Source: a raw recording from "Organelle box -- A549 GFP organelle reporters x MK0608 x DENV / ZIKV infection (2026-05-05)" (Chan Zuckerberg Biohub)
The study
Live A549 human lung adenocarcinoma cells, each well with one GFP organelle marker and one mCherry virus reporter, are imaged with or without dengue or Zika virus, and with MK-0608 (an inhibitor of viral genome replication) or DMSO vehicle.

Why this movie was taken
It is one of 16 fields of well B3, uninfected with 30 µM MK-0608, a drug-only control; the uninfected DMSO comparison is well B2. Nobody chose it for what it shows. Top left: GFP-SEC61B (endoplasmic reticulum). Top right: label-free phase, one plane. Bottom left: mCherry pAL40, a dengue infection sensor; from general knowledge, such sensors are anchored in the endoplasmic reticulum and move into the nucleus when cut by the viral protease. Bottom right: merge, GFP green, mCherry magenta. Spinning-disk confocal, 0.353 µm per pixel; 4 frames at 0, 6, 12 and 18 h after the first; drug timing is not given. GFP is a maximum projection that may not span the full cell depth; gamma 0.7, fixed contrast, bright parts may saturate. No bleaching, drift or focus correction. Cells may move, divide or detach unseen between frames.

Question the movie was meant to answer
In uninfected cells given MK-0608, do the endoplasmic reticulum marker, the sensor's distribution, or cell shape and number change over 18 h?

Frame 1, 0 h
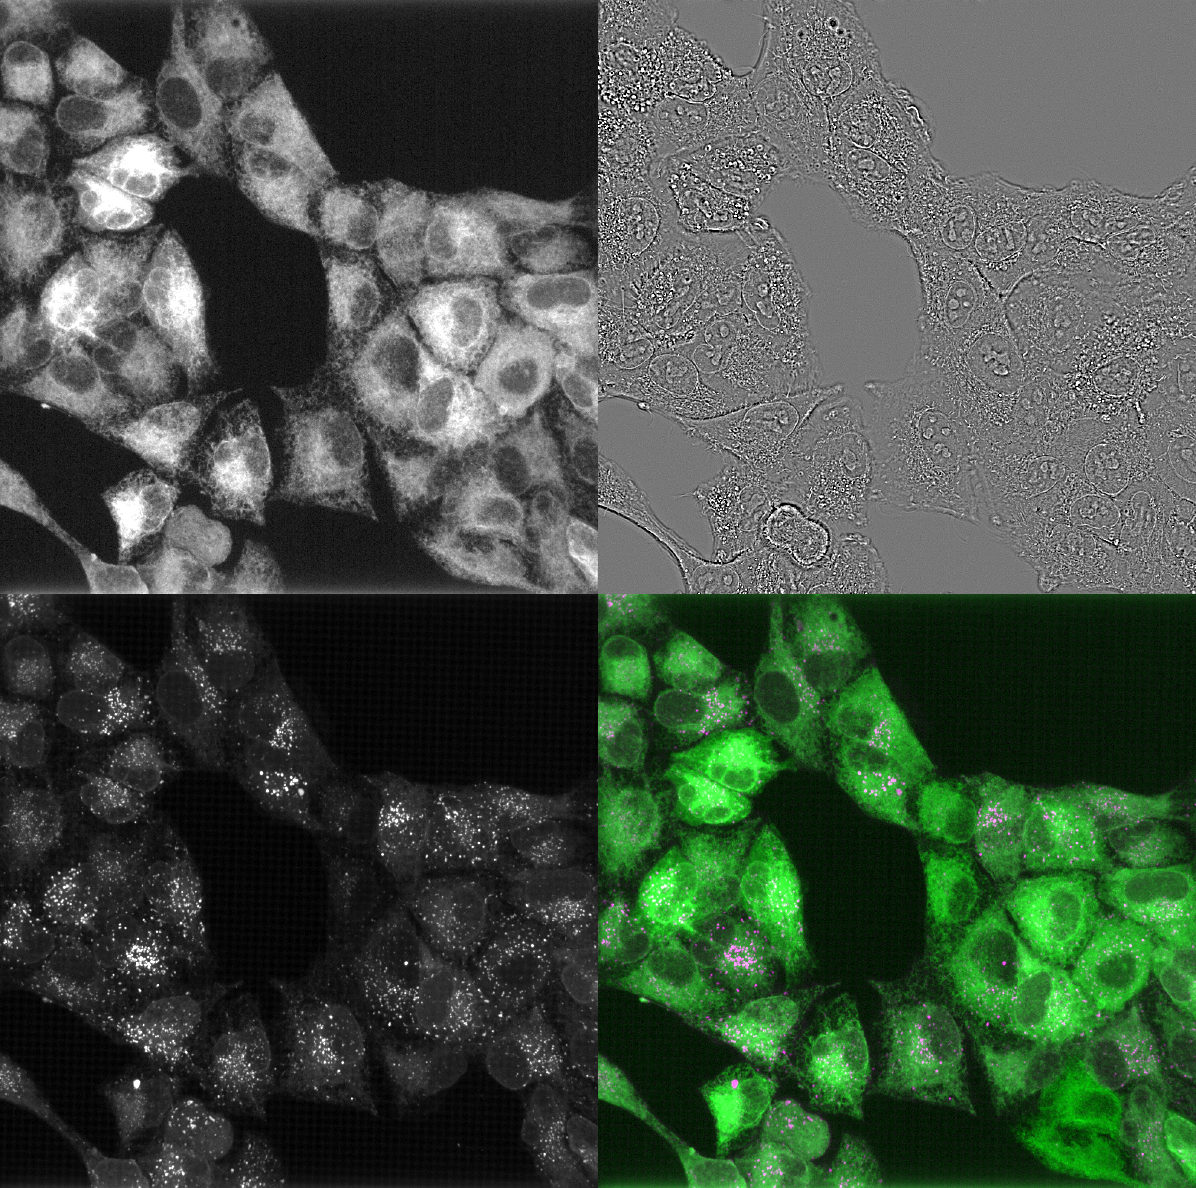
These A549 cells form a spread but incomplete epithelial sheet, with about a quarter of the field still open substrate they could move into. GFP-SEC61B, a subunit of the channel that passes new proteins into the endoplasmic reticulum (ER), marks a membrane system continuous with the nuclear envelope. It rims the nuclei, is dense around them and thins into a network in flat cell margins. Its level varies widely between neighbours, probably reflecting expression and cell thickness.

The dengue sensor should stay on ER membranes until viral protease frees it to enter the nucleus, as a related ER-anchored reporter does [PMC9640912]. With no virus, it shows faint cytoplasmic and nuclear-rim signal plus many bright puncta, often clustered beside the nucleus. These may be lysosomes, where mCherry resists degradation, or sensor aggregates. Most nuclei also look faintly filled, at roughly three quarters of the diffuse signal around them. Without protease this is a background, either uncleaved or nonspecifically cut sensor or light from ER above and below the nucleus, and real activation would have to exceed it.

MK-0608, a nucleoside analogue, blocks viral RNA synthesis once converted to its triphosphate [PMC4862633]; here the test is whether it disturbs the host cell by itself. Most cells look healthy, adherent and flat, with distinct nucleoli, though a few already have lobed or multiple nuclei. One rounded, two-lobed cell has SEC61B signal with no clear nuclear void, so it is probably dividing, though detachment is possible. Because drug timing is unknown, this may not be an untreated baseline.

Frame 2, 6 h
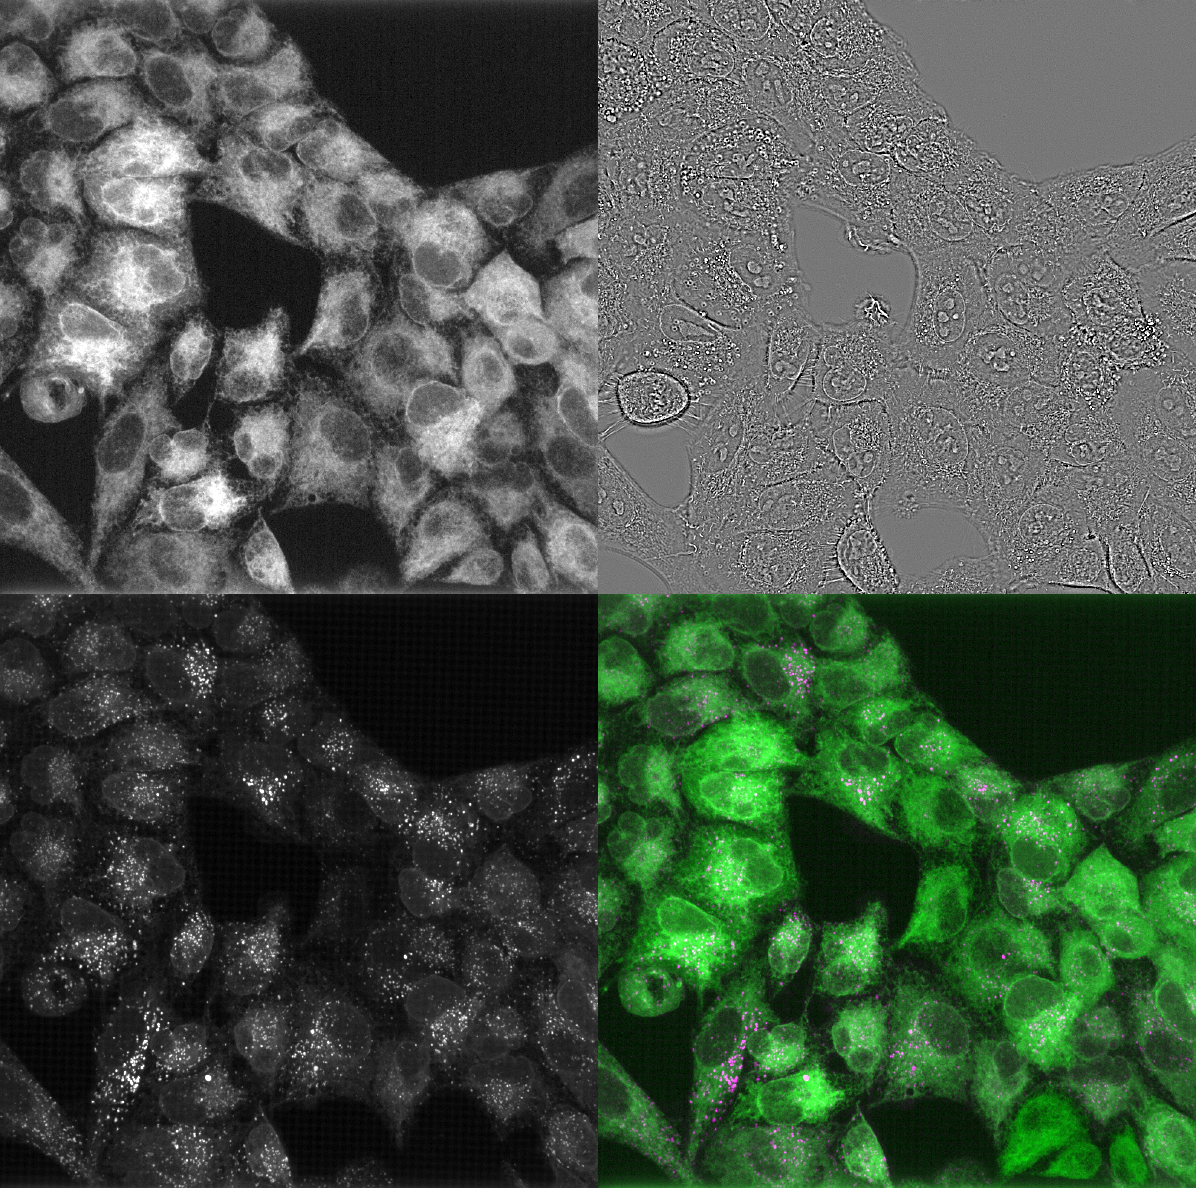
The cells remain motile and still enter mitosis, arguing against acute toxicity from MK-0608. Cells have moved into the lower part of the central gap, and one extends a ruffled protrusion into it, suggesting actin-driven crawling; open substrate has fallen from about 25% to 15% of the field. A paired set of very bright cells has flattened, its bright area growing by about 30%, and looks less intense, probably as their ER spread thinner rather than because they lost SEC61B.

At the left, a rounded cell held by retraction fibres has SEC61B around a dark central zone, as expected when condensed chromosomes exclude ER; it is probably near metaphase. The earlier two-lobed cell is no longer recognisable. It may have divided and respread, but six hours is too long to identify daughters, and more cells in view could also reflect migration.

Several cells have lobed or multiple nuclei, but such cells were present at 0 h. The sensor stays mainly in cytoplasmic puncta, and the faint nuclear background relative to the cytoplasm has not risen, as expected without viral protease.

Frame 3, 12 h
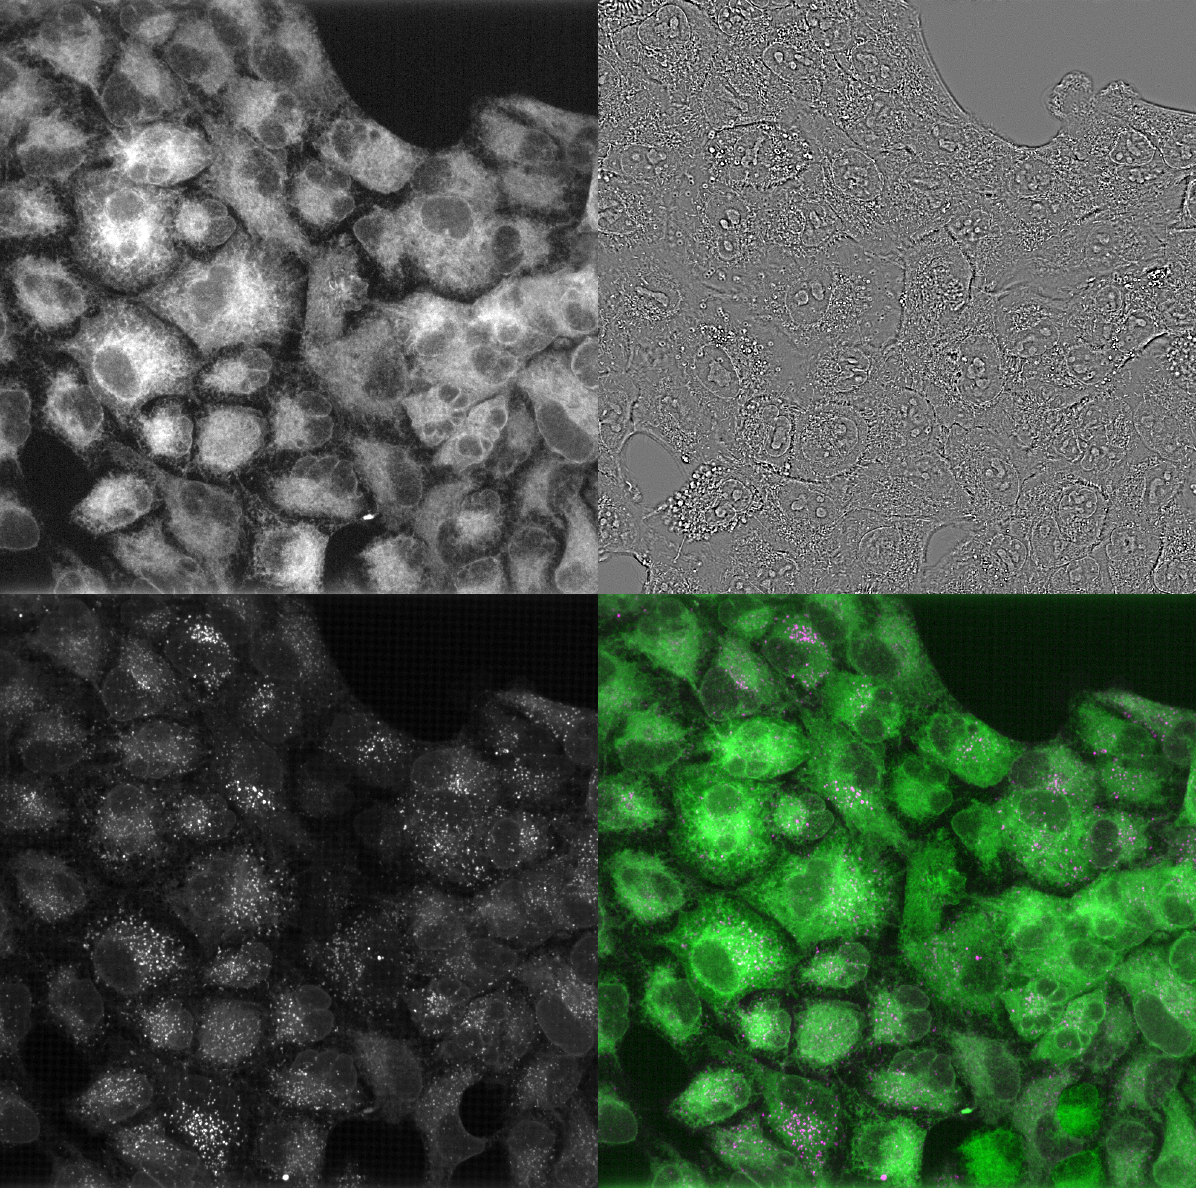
The sheet keeps spreading, but abnormal nuclear partitioning has become more obvious. Cells have closed the central gap and advanced along the upper free margin, where phase shows a rounded bleb or ruffle, so adhesion and motility persist in MK-0608.

Many more cells now have SEC61B-lined envelopes around several nuclear lobes or separate small nuclei, and some of the clearest stand in adjacent pairs. Below centre, two small cells with two- and three-lobed nuclei occupy the place where one large cell with a single oval nucleus lay at 6 h; right of centre, two small cells with many tiny compartments lie where one bright cell had one large nucleus. These are probably sisters of divisions that fell between frames, though neither mitosis was seen. Chromosome missegregation, or envelope sealing around poorly gathered chromosomes, would produce this because ER membranes rebuild an envelope around each chromatin group; folding of one nucleus is also possible. Such cells existed earlier, and uninfected DMSO fields also contain them and show more with time, so the drug is not needed to explain them; a property of this cell line or imaging stress are candidates.

The rounded mitotic cell is gone, its outcome unseen. A very granular cell near the lower-left gap may be stressed, but similar granular cells with intact ER were present at 0 and 6 h. The sensor stays mainly punctate and cytoplasmic, with the same faint nuclear background.

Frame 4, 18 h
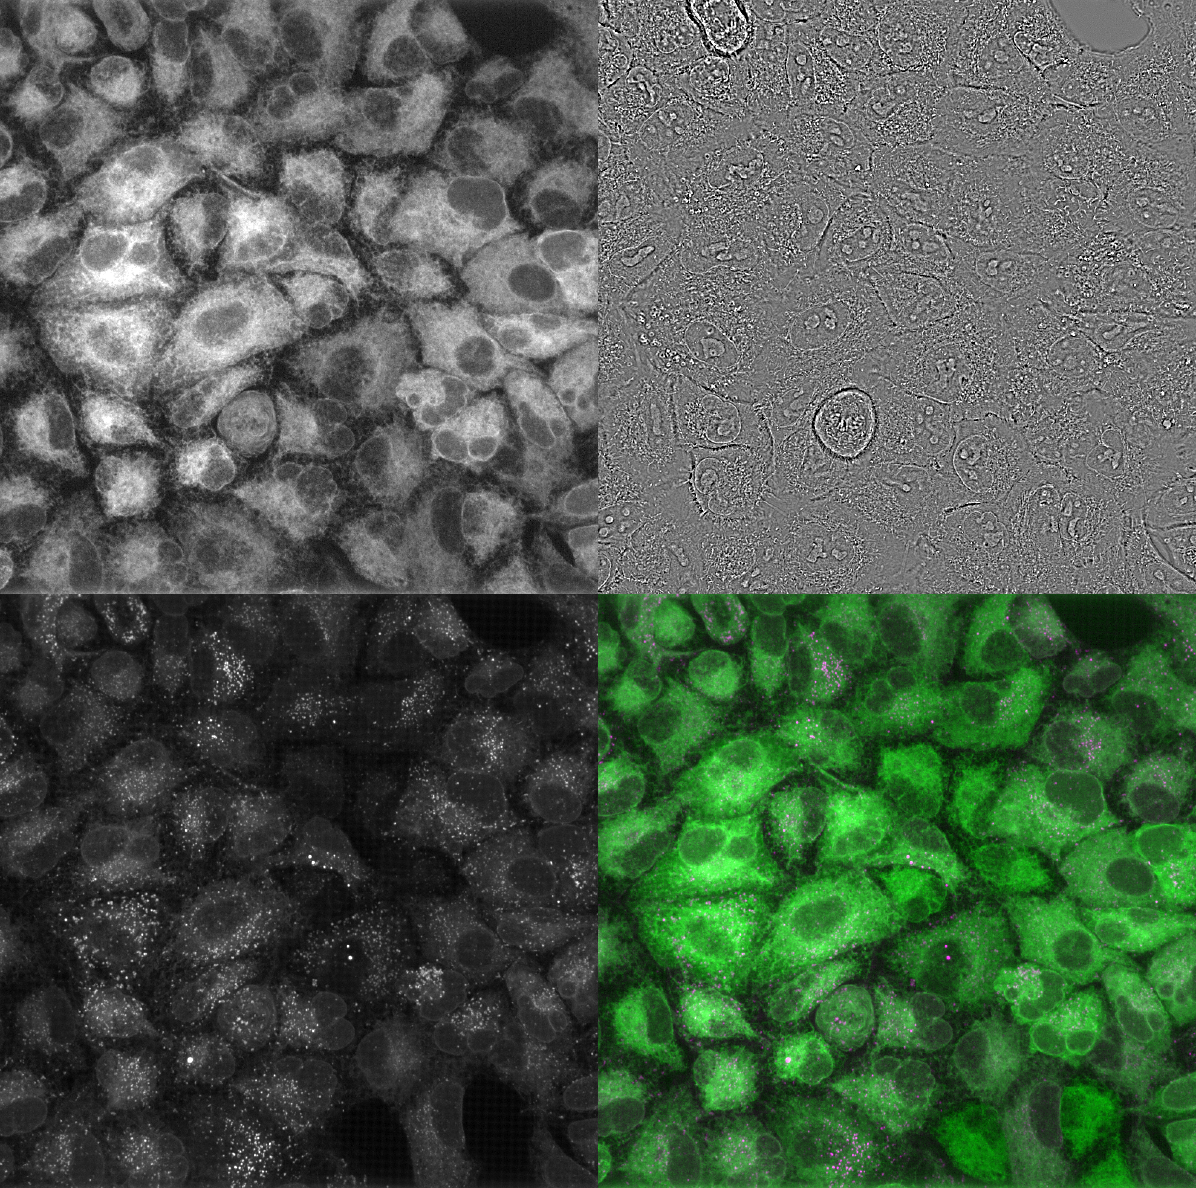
The sheet is closing to near confluence, so cells still crawl, adhere and round up after at least 18 h in the field. They have covered most of the upper free area and filled the small lower gaps, leaving only about 1% of the field open. Two cells, at the upper left and below centre, are rounded in phase. Both are probably in mitosis, though early detachment is possible: the lower one has SEC61B across its body without a clear nuclear void, and the upper one has SEC61B and sensor puncta around an elongated dark zone.

The two multilobed cells right of centre are still there, but their nuclei have changed: the many tiny SEC61B-lined compartments of 12 h have given way to a few larger ones, with one small nucleus left apart in the upper cell. Separate nuclear compartments have probably merged or swollen after mitosis, though the tiny ones could also lie out of view. The pair below centre keeps lobed nuclei, one cell still two-lobed and the other now with one small and one large lobe. Survival of all four cells, still spread, argues against apoptotic fragmentation, and the remodelling argues against a fixed state. DMSO fields also contain such cells at 18 h, so they are not specific to MK-0608.

SEC61B remains reticular and perinuclear, without widespread ER collapse or vacuolation. The sensor stays mainly punctate and cytoplasmic, its puncta dimmer than at 0 h and its faint nuclear background no higher. Several SEC61B-positive cells show almost no sensor, so those cells could not report protease activity.

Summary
A549 cells hold a continuous ER and nuclear envelope, marked by SEC61B, and a dengue sensor that should stay on ER membranes unless viral protease cuts it. At 0 h the cells formed an incomplete sheet, with reticular ER around the nuclei and sensor in bright puncta plus faint cytoplasmic and nuclear signal. By 6 h they had crawled into the central gap, and one rounded cell had SEC61B around a dark centre, probably condensed chromosomes near metaphase. By 12 h the central gap was closed, and lobed or multiple nuclear compartments, present from the start, were more conspicuous, partly in adjacent cells that are probably sisters. By 18 h the sheet was nearly confluent, two rounded cells were probably mitotic, and the most fragmented nuclei had changed to fewer, larger compartments. Migration and probably proliferation filled the space, though no division was followed to completion. The ER stayed reticular, and nuclear sensor never rose above its background.

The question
Largely no drug-specific change is visible, within one field per time and one well per condition. SEC61B shows no widespread collapse or vacuolation; its mean level in cells changes by less than 10%, so the early dimming of the brightest cells is probably spreading, not general loss or bleaching. The sensor stays mainly punctate, with nuclear signal steady at roughly 0.7 to 0.8 of the surrounding diffuse signal; DMSO cells at 0 and 18 h gave the same range. Puncta dim by about 30%, and by 23 to 26% in three DMSO fields. Shape and number do change: open substrate falls from about 25% to 1%, cells in view rise from roughly 45 to 70 by eye, and lobed nuclei become more obvious. DMSO fields from B2 also fill in and show lobed nuclei from 0 h, more by 18 h. Small drug effects on their frequency or on growth cannot be excluded without blinded counts, replicate wells and the drug timing.

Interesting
1. Many cells have several SEC61B-lined nuclear compartments, with and without MK-0608. At two places one cell with a single nucleus at 6 h was replaced by two small multilobed cells at 12 h, suggesting a mitotic origin. I am confident of the compartments and their presence in DMSO, fairly sure of the sisters, and guessing at missegregation or imaging stress. Test: DNA and lamin staining, blinded counts, and imaging every few minutes through mitosis, with an unimaged control.

2. Sensor-poor, SEC61B-positive cells occur in every frame, often as neighbours, as at the lower right, and also in DMSO. They may be clones that silenced or never received the reporter. I am fairly sure of the low signal, less of clonality. Test: sort them, measure sensor DNA and transcript, and infect them to find the fraction of blind cells.

3. Sensor puncta cluster beside many nuclei without virus and dim over 18 h in both conditions, while diffuse sensor does not fall. They may be lysosomes holding degradation-resistant mCherry, or aggregates; dilution, turnover or bleaching of bright puncta could explain the dimming, but the drug is not needed. Identity is a guess. Test: LAMP1 or LysoTracker co-imaging, lysosomal inhibition, and a bleaching control.

